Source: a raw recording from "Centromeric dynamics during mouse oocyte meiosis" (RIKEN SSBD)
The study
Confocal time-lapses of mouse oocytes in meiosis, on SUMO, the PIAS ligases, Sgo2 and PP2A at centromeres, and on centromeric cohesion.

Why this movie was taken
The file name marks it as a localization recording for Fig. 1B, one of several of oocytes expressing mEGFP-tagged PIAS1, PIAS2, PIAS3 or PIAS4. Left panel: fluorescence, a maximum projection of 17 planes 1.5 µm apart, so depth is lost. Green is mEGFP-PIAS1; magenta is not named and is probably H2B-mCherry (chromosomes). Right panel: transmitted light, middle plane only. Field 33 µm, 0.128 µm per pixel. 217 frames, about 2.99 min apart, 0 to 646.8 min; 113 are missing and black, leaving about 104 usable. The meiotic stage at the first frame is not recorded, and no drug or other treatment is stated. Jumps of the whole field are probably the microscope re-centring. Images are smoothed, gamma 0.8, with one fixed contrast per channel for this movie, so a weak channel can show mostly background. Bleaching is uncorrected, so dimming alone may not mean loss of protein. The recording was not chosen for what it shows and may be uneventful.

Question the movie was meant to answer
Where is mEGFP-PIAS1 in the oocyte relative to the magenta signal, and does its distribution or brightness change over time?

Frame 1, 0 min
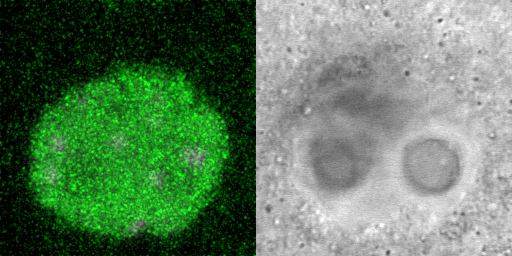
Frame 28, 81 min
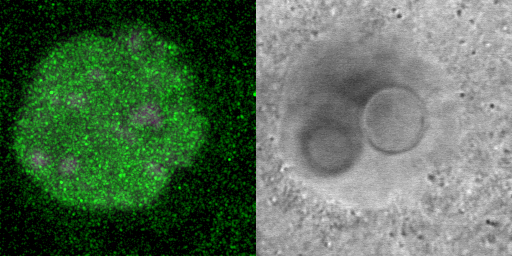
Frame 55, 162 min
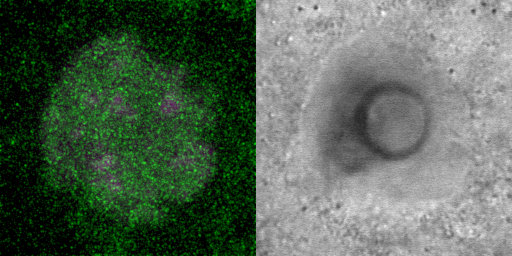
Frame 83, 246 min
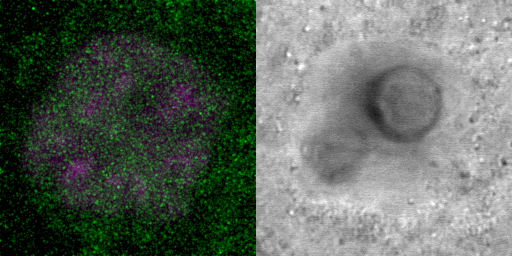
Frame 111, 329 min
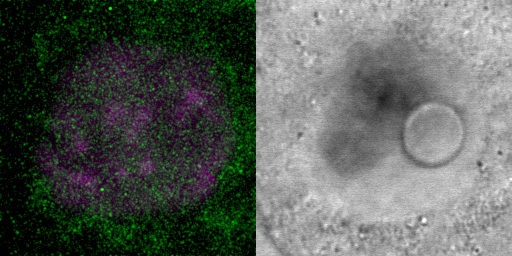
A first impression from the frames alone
Nuclear PIAS1 fades hours before envelope breakdown while the probable H2B haze rises in the same nucleus. Seen: mEGFP-PIAS1 starts as a strong, sharply bounded nuclear pool and loses most of its excess over cytoplasm by about 250 min. Over the same period the envelope still excludes granules, the nucleolus-like bodies persist and the probable H2B haze grows. Cytoplasmic PIAS1 signal, nearly absent at the start, becomes slightly visible. Inference: a general leak fits poorly, because granules stay out and the H2B edge stays sharp, although chromatin-bound H2B reports leaks weakly. Bleaching alone should lower both compartments. Regulated export, reduced import or nuclear turnover of PIAS1 during prolonged prophase remain open, perhaps combined with bleaching. My notes compare three other PIAS1 recordings in which the main loss came at breakdown, so the slow phase may be particular to long arrest.

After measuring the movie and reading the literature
Tagged PIAS1 slowly dims in a stalled nucleus
In one mouse egg cell whose nucleus stayed intact for almost nine hours under the microscope, the fluorescent tag on the protein PIAS1 dimmed to a small remnant; bleaching by repeated laser scans is the likeliest cause, but this was not tested and real loss of the protein cannot be excluded.

This is one oocyte, and the deciding test, a tag-only nuclear protein or a change in laser dose, does not exist in the data. The fading is seen; its cause is untested.

The oocyte kept its germinal vesicle for about 525 minutes, far longer than its PIAS1 sisters. Its nuclear PIAS1 signal fell from 134.6 to about 38 by frame 85, and its excess over the surrounding cytoplasm by 83%. The probable H2B signal rose about 30% in the same mask and became more diffuse, so loss of focus is unlikely. The nucleus stayed a barrier: the remaining green dropped abruptly only at frames 173-177, when the chromatin condensed, which argues against a general leak.

The reader's reasoning is weaker. Bleaching need not lower both compartments: the nucleus sits almost wholly in the scanned volume, while most of the cytoplasm lies outside it and can replace bleached molecules (inference). A rising mCherry signal is no control for GFP bleaching.

Of five other movies, only one, a PIAS3 oocyte, kept its nucleus long enough to compare. It faded as well, from 81 to 24, in nucleoplasm and foci, with no cytoplasmic gain. After area correction its rate was nearly constant, as steady bleaching would give. The other four, three PIAS1 and one PIAS4, broke down early and lost their signal mainly then, so they cannot test the slow phase.

Several measurements go against bleaching alone. PIAS1 loss accelerates, even after area correction, and a sigmoid fits better. The sigmoid also fits PIAS3 better, by a smaller margin once corrected. PIAS1 fades faster than PIAS3, and a same-session sibling was flat over its first seven frames. Near the nucleus, cytoplasmic green rises in step with the loss. Against export, the step is absent farther out, the signal is patchy and clipped, and a sibling's cytoplasm rises far more after breakdown, presumably from synthesis.

Could processing have made this? Simulated maximum projection, noise and clipping did not create a loss, but early clipping of faint signal, like the changing nuclear area, can distort the curve into a sigmoid. Raw stacks are needed.

I put bleaching of a poorly refilled nuclear pool at about 60%, degradation at 20%, export or reduced import at 17%. The source paper was not available; the record says bleaching is uncorrected. The nearest opened work models compartment-specific fluorescence loss; PIAS1 turnover by RNF4 is known in human cells. What is left as new is small: two stalled oocytes with dimming PIAS fusions.

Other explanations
Nuclear degradation or turnover without enough resupply, about 20%. For: accelerating loss; PIAS1 is an RNF4/proteasome target in human cells. Against: that paper says only a small fraction of PIAS1 is affected. Not separable from bleaching here.
Net export or reduced import, about 17%. For: at 20-40 px the cytoplasm tracks nuclear loss better than time even with the brightness-jump frames removed (BIC 49.1 v 64.5), and the gain is of the order expected from about 40-fold dilution of about 98 units (inference). Against: beyond 40 px, loss does no better than a constant (109.2 v 109.8); a patchy, clipped signal; a sibling's cytoplasm rises from about 8 to 75 after breakdown (L10), so synthesis alone can raise it; PIAS3 fades with no rise.
General envelope leak, under 3%. Against: residual green stays nuclear until frames 173-177, granules stay out.
Focus, depth or display effect as main cause of the loss, about 2%. Against: magenta rises in the same mask and the scale is fixed. Area change, maximum projection and clipping can distort the curve's shape, not produce a fivefold loss.
Missing frames do not separate dose from time: the three Fig1B movies lack different frames (36 missing in all three, a check, about what independent loss would give), suggesting copy losses.

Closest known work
Nearest opened: PMC9269098 (passages), fluorescence loss in photobleaching in living cells, modelled with nucleus and cytoplasm exchanging. Same: compartments lose fluorescence at their own rates when exchange is limited. Differs: deliberate bleaching, other proteins, not oocytes. What is left beyond it is only that two PIAS fusions dim in long-intact oocyte nuclei, with cause unknown.
PMC5703878 (passages): PIAS1 is ubiquitylated by RNF4 and targeted to the proteasome in U2OS cells. Same: a possible PIAS1 turnover route. Differs: somatic cells, small fraction, no prophase time course.
PMC4049815 (abstract only): necdin promotes PIAS1 degradation. Differs: not oocytes.
PMC4616058 (passages): SENP3 in mouse oocytes at meiotic resumption. Same stage and pathway; no PIAS time course in the passages returned.
PMC11496499 (passages): Aurora-B SUMOylation in mouse oocytes; no PIAS time course in the passages returned.
PMC12017502 (passages): SGO2 and separase in mouse oocytes; nothing on PIAS in the passages returned.

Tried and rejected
Missing frames to separate dose from time: gaps differ between movies and look like copy losses; interval regression unstable.
Sibling early slopes as a bleaching control: too short. Frames 1-7: this movie about -6%, L10 about -2.5%, L2 0%.
Import that wanes plus constant loss: beats exponential on the PIAS1 mean (BIC 177 v 244) but loses to a sigmoid (146).
PIAS3's early rise (+0.006 per frame) as proof of waning import: dropped, since it vanishes after area correction (-0.0055 over frames 1-40).
Mass balance: undecided because of clipping and maximum projection. The far-field measure did register release in L2 (0.55 to about 1.3).
Simulated projection, noise and clipping: cannot produce the loss, can distort its early shape.

